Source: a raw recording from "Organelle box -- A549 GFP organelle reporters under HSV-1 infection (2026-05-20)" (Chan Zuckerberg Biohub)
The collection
Live A549 human lung adenocarcinoma cells, each well carrying one GFP-tagged organelle marker, were filmed uninfected or infected with mCherry-tagged herpes simplex virus 1 (HSV-1). This marker has 16 infected fields (well B5) and 9 uninfected control fields (well A5). Fields of one well may overlap and are not independent replicates.

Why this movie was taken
It is one infected field (well B5, MOI 3) of the ribosome-marker set; nobody chose it for what it shows, and it may be uneventful. Four panels show the same field. Top left: GFP-tagged RPL36, a ribosome marker, as the archive's maximum projection, which may not span the cells' whole depth. Top right: label-free phase reconstructed from brightfield, one plane. Bottom left: the virus's mCherry, which fills infected cells, one plane. Bottom right: Hoechst (DNA), one plane. Spinning-disk confocal, 0.349 µm per pixel; 8 frames, at 0, 3, 6, 9, 12, 15, 18 and 21 h after virus was added. Cells can move, divide or detach unseen between frames. Contrast is fixed; fluorescence is shown with gamma 0.7 and the brightest parts can saturate. Bleaching, drift and focus are uncorrected.

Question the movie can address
Do the ribosome marker, nuclei, cell shape and viral mCherry signal change over 21 h after virus addition, and if so when and in which cells?

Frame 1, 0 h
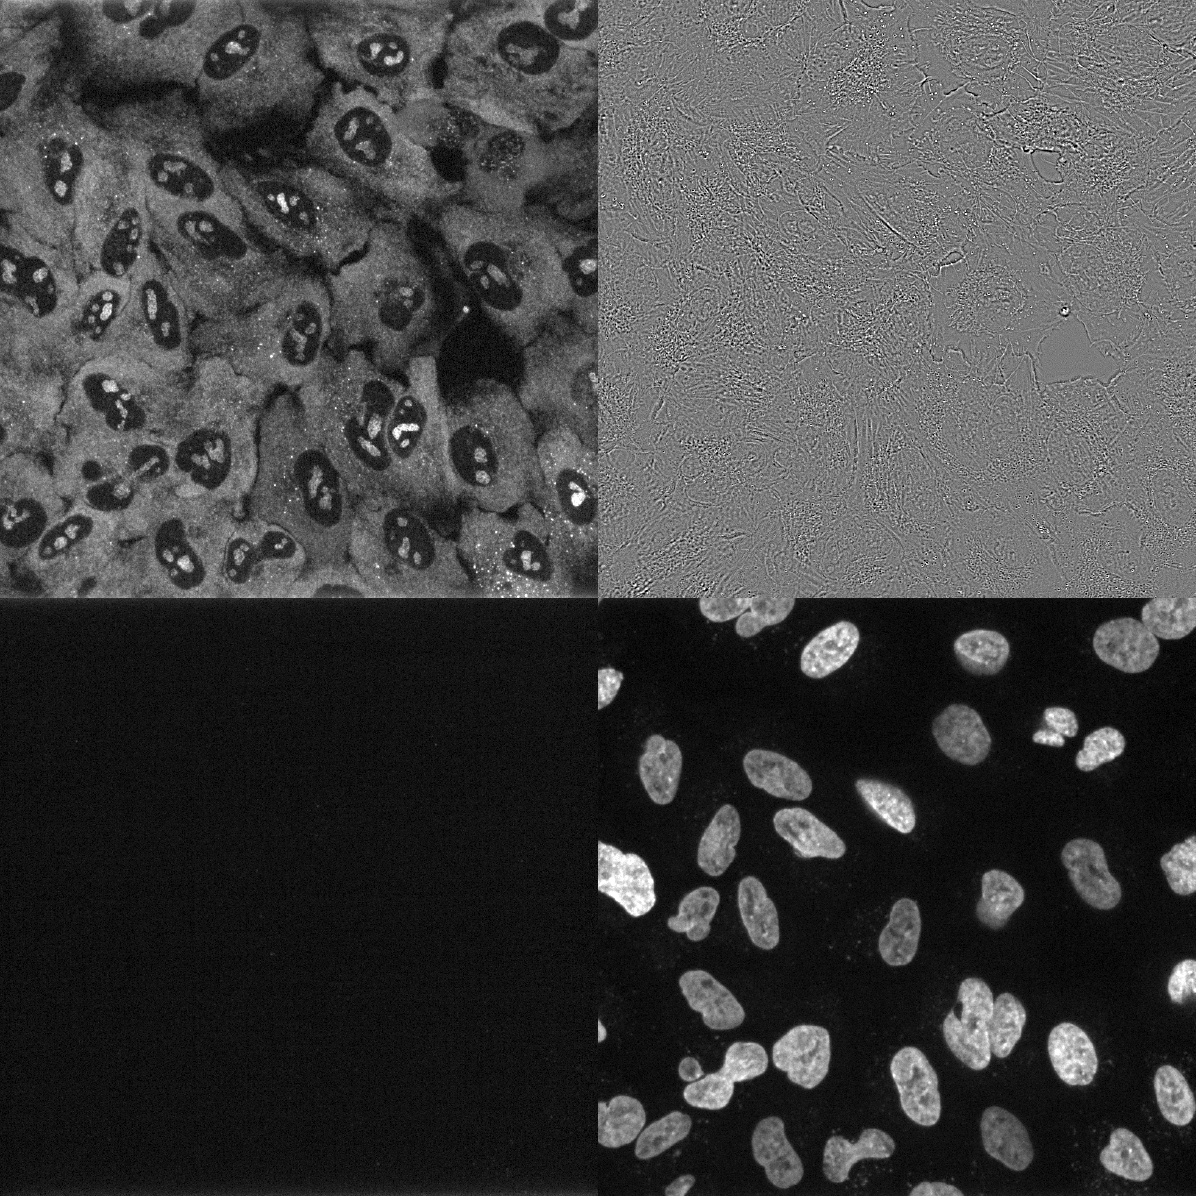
These A549 cells are running a normal ribosome supply line, which HSV-1 is about to compete for. RPL36, a large-subunit protein, is made in the cytoplasm, imported into the nucleus, assembled into pre-60S particles in nucleoli and exported to complete translating ribosomes. The GFP tag shows this steady state: RPL36 is concentrated in several irregular nucleoli per nucleus, sparse in the surrounding nucleoplasm and spread through the cytoplasm. Hoechst-poor patches in many nuclei fit those nucleoli, where DNA is scarce.

The cells form a flat, well-spread, nearly confluent sheet with a few gaps. Most nuclei are oval interphase nuclei, but some are already lobed, and one cell has a small separate DNA body, probably a micronucleus. Two neighbouring nuclei near the upper right are small (about 170-190 µm² against a typical 280 µm²), Hoechst-bright and hold only fine RPL36 specks; they are probably sisters just out of mitosis, before their nucleoli re-form. Such differences predate any viral effect and set the baseline.

No cell shows mCherry above background, as expected before viral genes have been expressed; this says nothing about how many particles have bound. In other work, HSV-1 delivers its DNA through nuclear pores, builds replication compartments that displace host chromatin, remodels nucleoli and degrades host mRNA while still needing host ribosomes. The movie can test whether RPL36 distribution, nuclei and cell shape change alongside viral expression.

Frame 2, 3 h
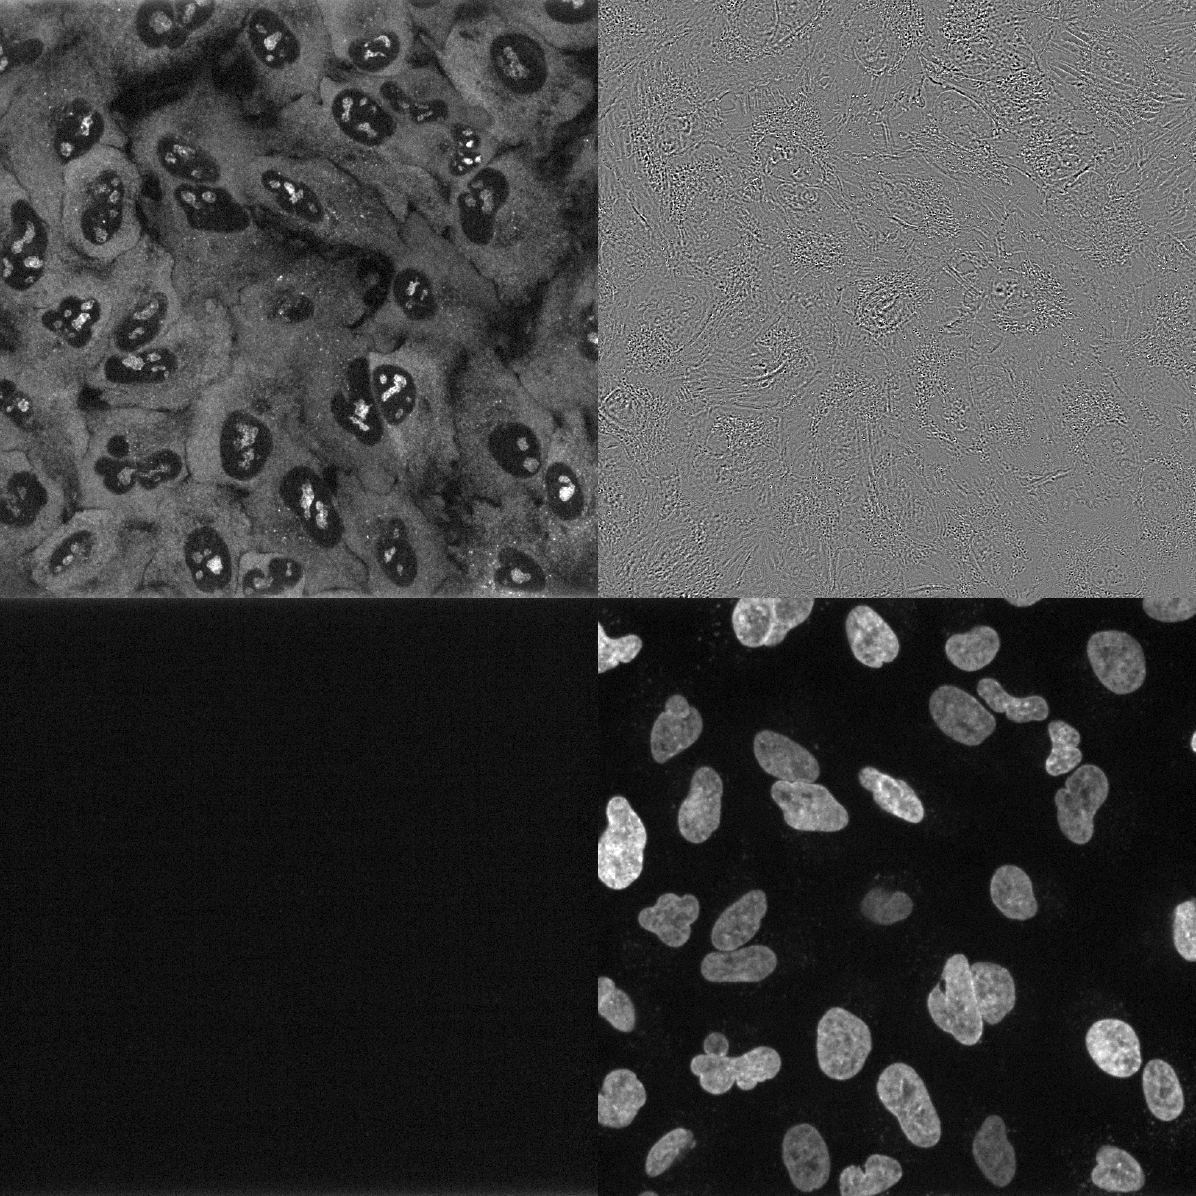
The cells are still behaving like an uninfected sheet at 3 h. None shows mCherry above background, and RPL36 remains concentrated in well-defined nucleoli and spread through the cytoplasm, so ribosome assembly shows no visible disruption. Viral genomes may already be in nuclei, with immediate-early genes active, but this reporter would not reveal that before enough mCherry has been made and matured.

The cells remain motile: they have shifted position, and neighbours have spread thin cytoplasm across the large gap on the right.

The two small, specked nuclei at the upper right are now lobed, less Hoechst-bright and hold distinct nucleoli. This supports sisters leaving mitosis, fusing prenucleolar bodies into nucleoli as chromatin decondenses, though no division was seen.

One central nucleus looks dim in both RPL36 and Hoechst; its cell may be thicker, placing the nucleus out of focus. The lobed nucleus with its micronucleus persists, supporting a pre-existing abnormality.

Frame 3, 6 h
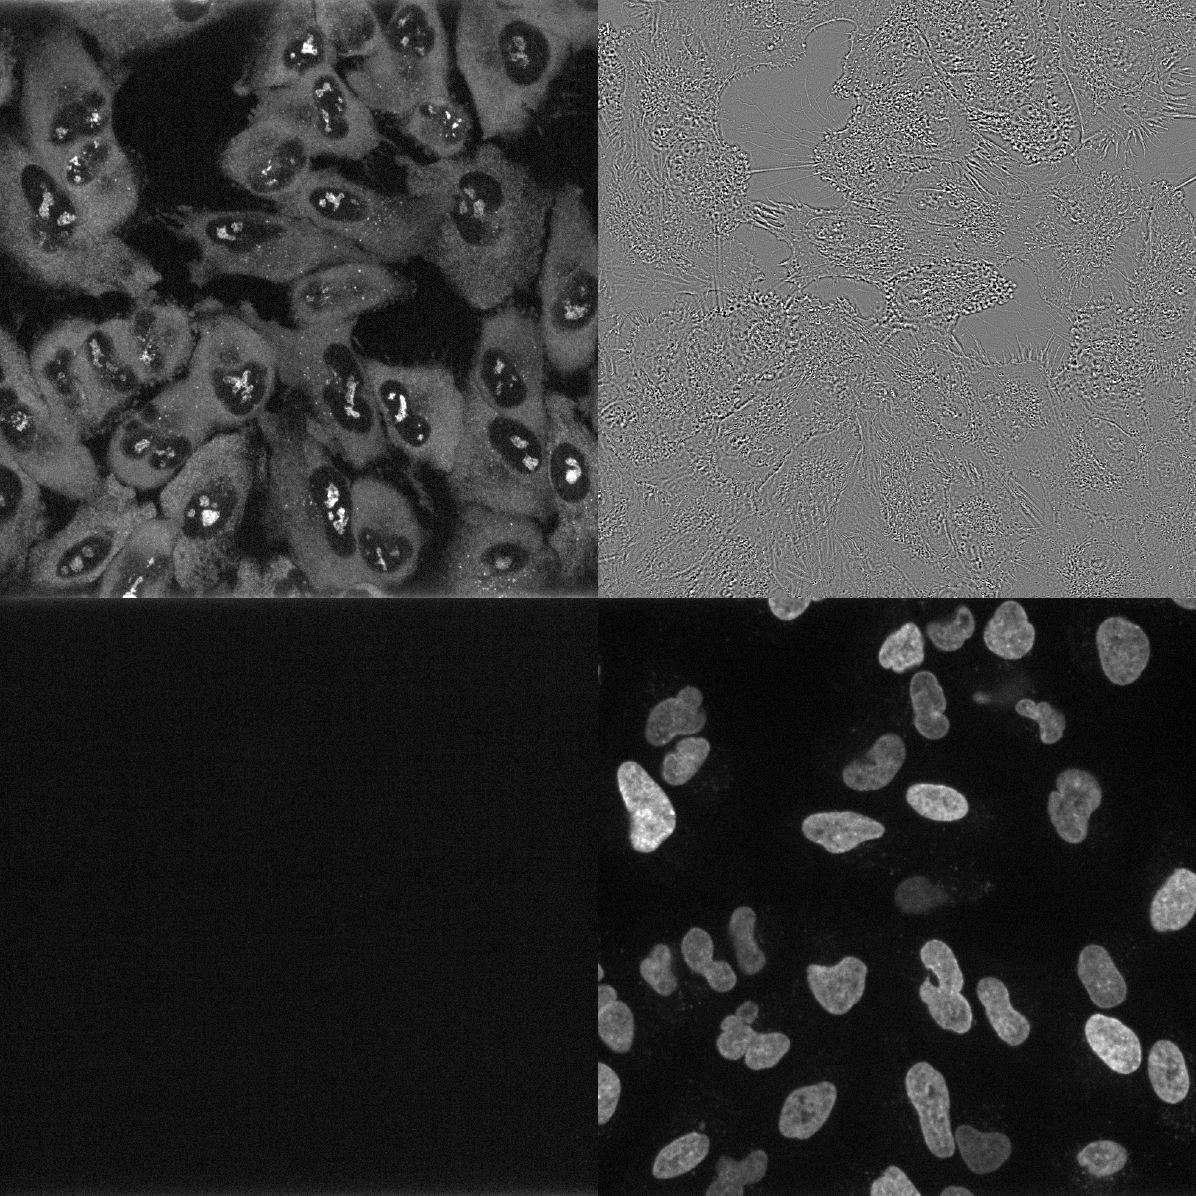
The cells have switched from spreading to pulling back, the first sheet-wide change in this movie. Between 3 and 6 h the continuous layer opened into large cell-free gaps, and cells now cover about nine-tenths of the field. Retraction fibres and spiky trailing edges bordering them in phase show margins contracting while some adhesions held. Actomyosin tension probably outpaced adhesion, both to the substrate and between neighbours.

HSV-1 is known to cause early contraction and loosened contacts. Uninfected control fields, imaged on the same schedule, spread and fill their gaps over this interval, so repeated imaging alone does not explain the retraction; virus or another difference between the two wells could.

Viral expression is probably just reaching detection in one cell of the upper group, where a very faint mCherry patch matches the cell's outline. The rest stay at background although nearly all are contracting, so shape changes before most cells show reporter.

RPL36 still concentrates in nucleoli, with contrast against the nucleoplasm and size little changed overall. Hoechst shows no clear chromatin displacement to suggest large replication compartments. The central dim nucleus now sits in a narrow, granular, contracted cell, supporting a thick cell with its nucleus out of focus. The lobed nucleus and its micronucleus persist.

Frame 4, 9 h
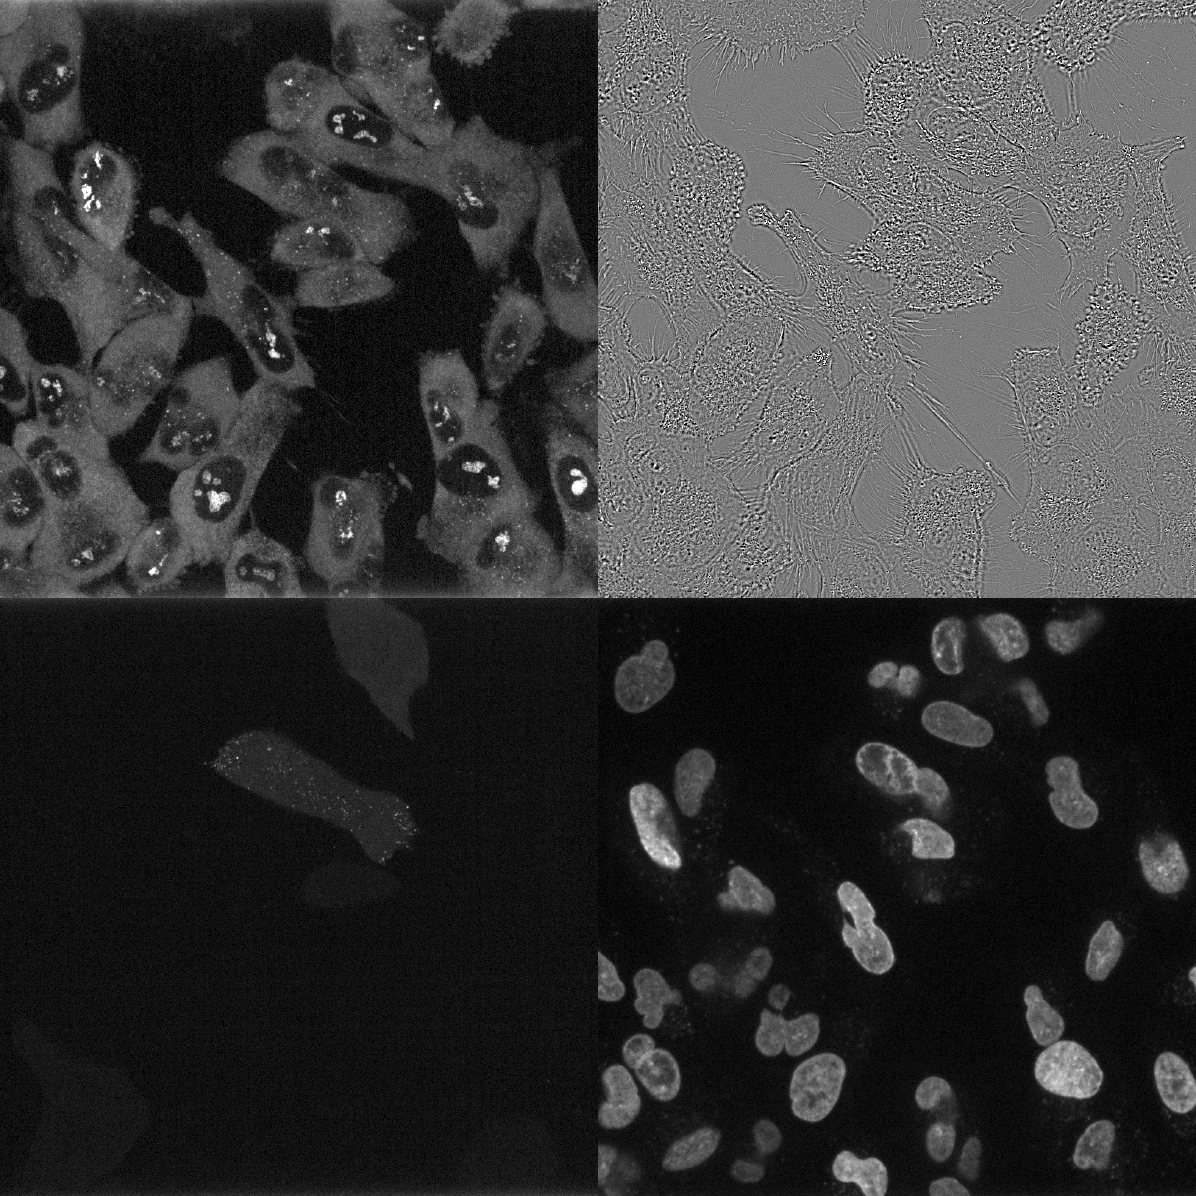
Viral gene expression has now become clearly detectable, in a minority of cells. Between 6 and 9 h, mCherry rises well above background in an elongated cell of the upper cluster, which was probably the faint cell at 6 h, and in a neighbour above it. Three more cells are faintly positive, about four times dimmer: a small oval cell below the cluster and cells at the lower left and lower right. Unequal start times fit other work, in which onset of HSV-1 expression differed between cells by more than 3 h (PMC5671993). The elongated cell also has puncta, densest near its ends, possibly reporter-bearing vesicles or viral assemblies.

Viral replication compartments have probably formed in that cell: its host chromatin is pushed into a bright rim and thin strands around Hoechst-poor regions. One nucleus in the upper mCherry-positive cell shows a similar rim. RPL36 in the elongated cell's nucleus is weak and dispersed, consistent with nucleolar remodelling, whereas many mCherry-negative cells keep bright nucleoli. Focus could exaggerate some differences, and a lobed or second nucleus lies beside the remodelled one.

The sheet contracts further, to about seven-tenths cover, and long retraction fibres persist. Many contracting cells lack mCherry, so retraction does not track reporter level; since uninfected control sheets keep filling, those cells may be infected below detection or responding to signals from infected neighbours.

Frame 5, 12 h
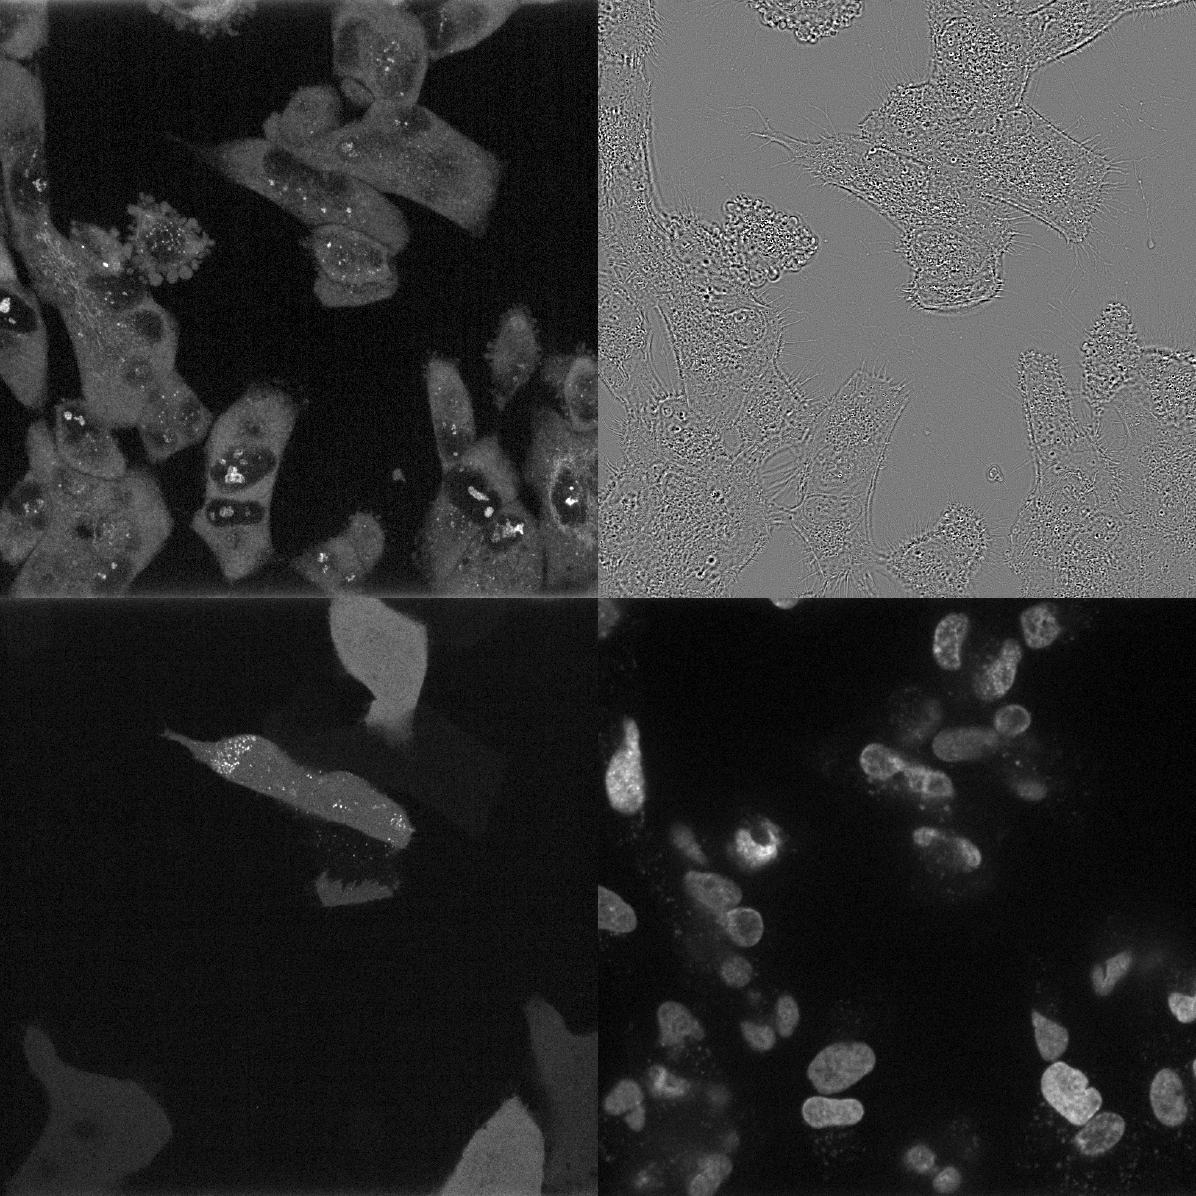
Cells are breaking into islands and, within these, neighbours are probably fusing. On the left, several cells with visible borders at 9 h now form one continuous RPL36-filled body around at least three nuclei, crossed by fine wavy RPL36 fibres. In the upper cluster the broad cell shows faint, even mCherry around three nuclei, where at 6 h separate cells lay. HSV-1 fusion proteins can merge neighbours, although cells could also have moved between frames.

Viral gene expression accelerates. mCherry brightens about five-fold in the upper cell and nearly three-fold in the elongated one; the faint lower-left and lower-right cells strengthen, and a right-hand neighbour turns positive. The small oval cell is now a bright strip beneath the cluster's lowest cell, whose body is dim but dotted with puncta. Puncta also gather toward the elongated cell's ends. Chromatin in both its nuclear lobes surrounds Hoechst-poor areas, supporting spreading replication compartments.

Nucleoli lose RPL36 steeply: the largest nucleolar region per nucleus shrinks from about 45 to 18 µm². Upper and left-hand nuclei keep only weak signal or specks, even where mCherry is barely detectable or absent, so the coupling is loose. Two lower-right mCherry-positive cells and the mCherry-negative lower central pair still have bright nucleoli.

One left-hand cell has rounded and blebbed, its chromatin condensed into a bright crescent. It may be dying, but has no detectable mCherry, so the virus cannot be assigned as the cause. The central elongated cell is no longer identifiable.

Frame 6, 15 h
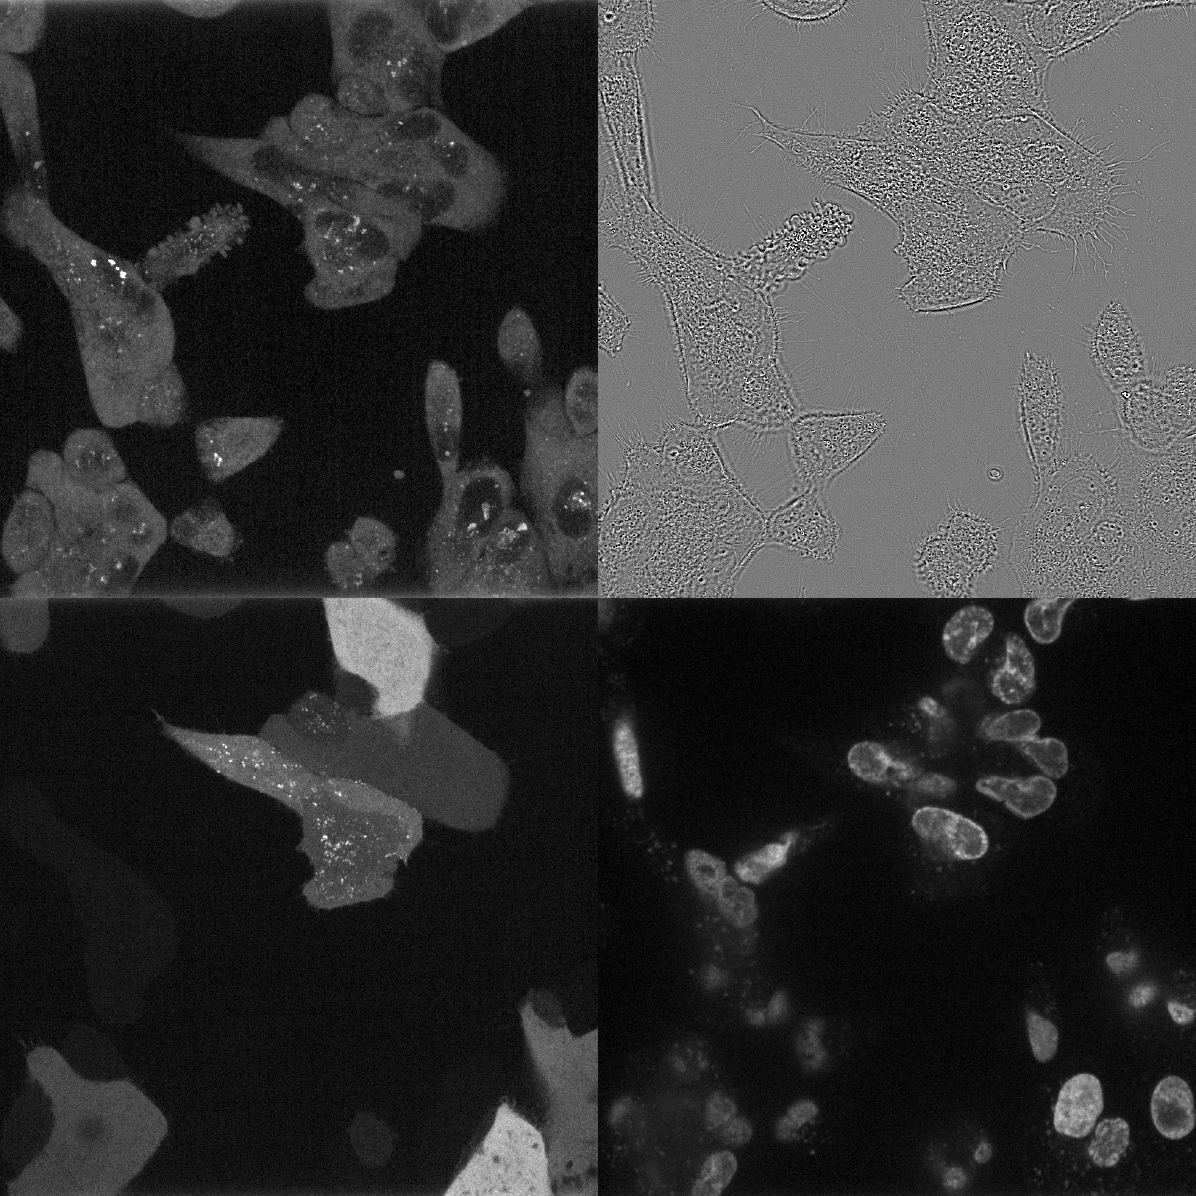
Viral gene expression is spreading through the field, and chromatin remodelling now involves most of the upper cluster. Between 12 and 15 h the broad upper cell brightens about seven-fold and the cluster's lowest cell becomes clearly mCherry-positive, no longer set off from the bright strip beneath it. The left-hand multinucleate body becomes faintly positive at one even level from end to end, as expected if its cells already share cytoplasm. Staggered entry or different rates of viral expression could explain the spread of onset; later spread is also possible.

Several upper nuclei now have sharp Hoechst rims around paler interiors, and the lowest cell's nucleus looks larger and rounder, consistent with growing replication compartments; in other work these expand about ten-fold between 6 and 11.5 h while chromatin is displaced to the nuclear edge (PMC6832731). RPL36 there leaves mostly dark nuclei lacking large nucleoli. Yet the strongly positive lower-right cells retain bright nucleolar RPL36 and less marginated chromatin, so reporter level alone does not predict nuclear state.

The mCherry-negative lower central pair is no longer recognisable; two small, contracted cells lie nearby, perhaps the same ones. The left-hand blebbed cell has apparently elongated while still blebbing, and its chromatin crescent is gone, so its death is not established.

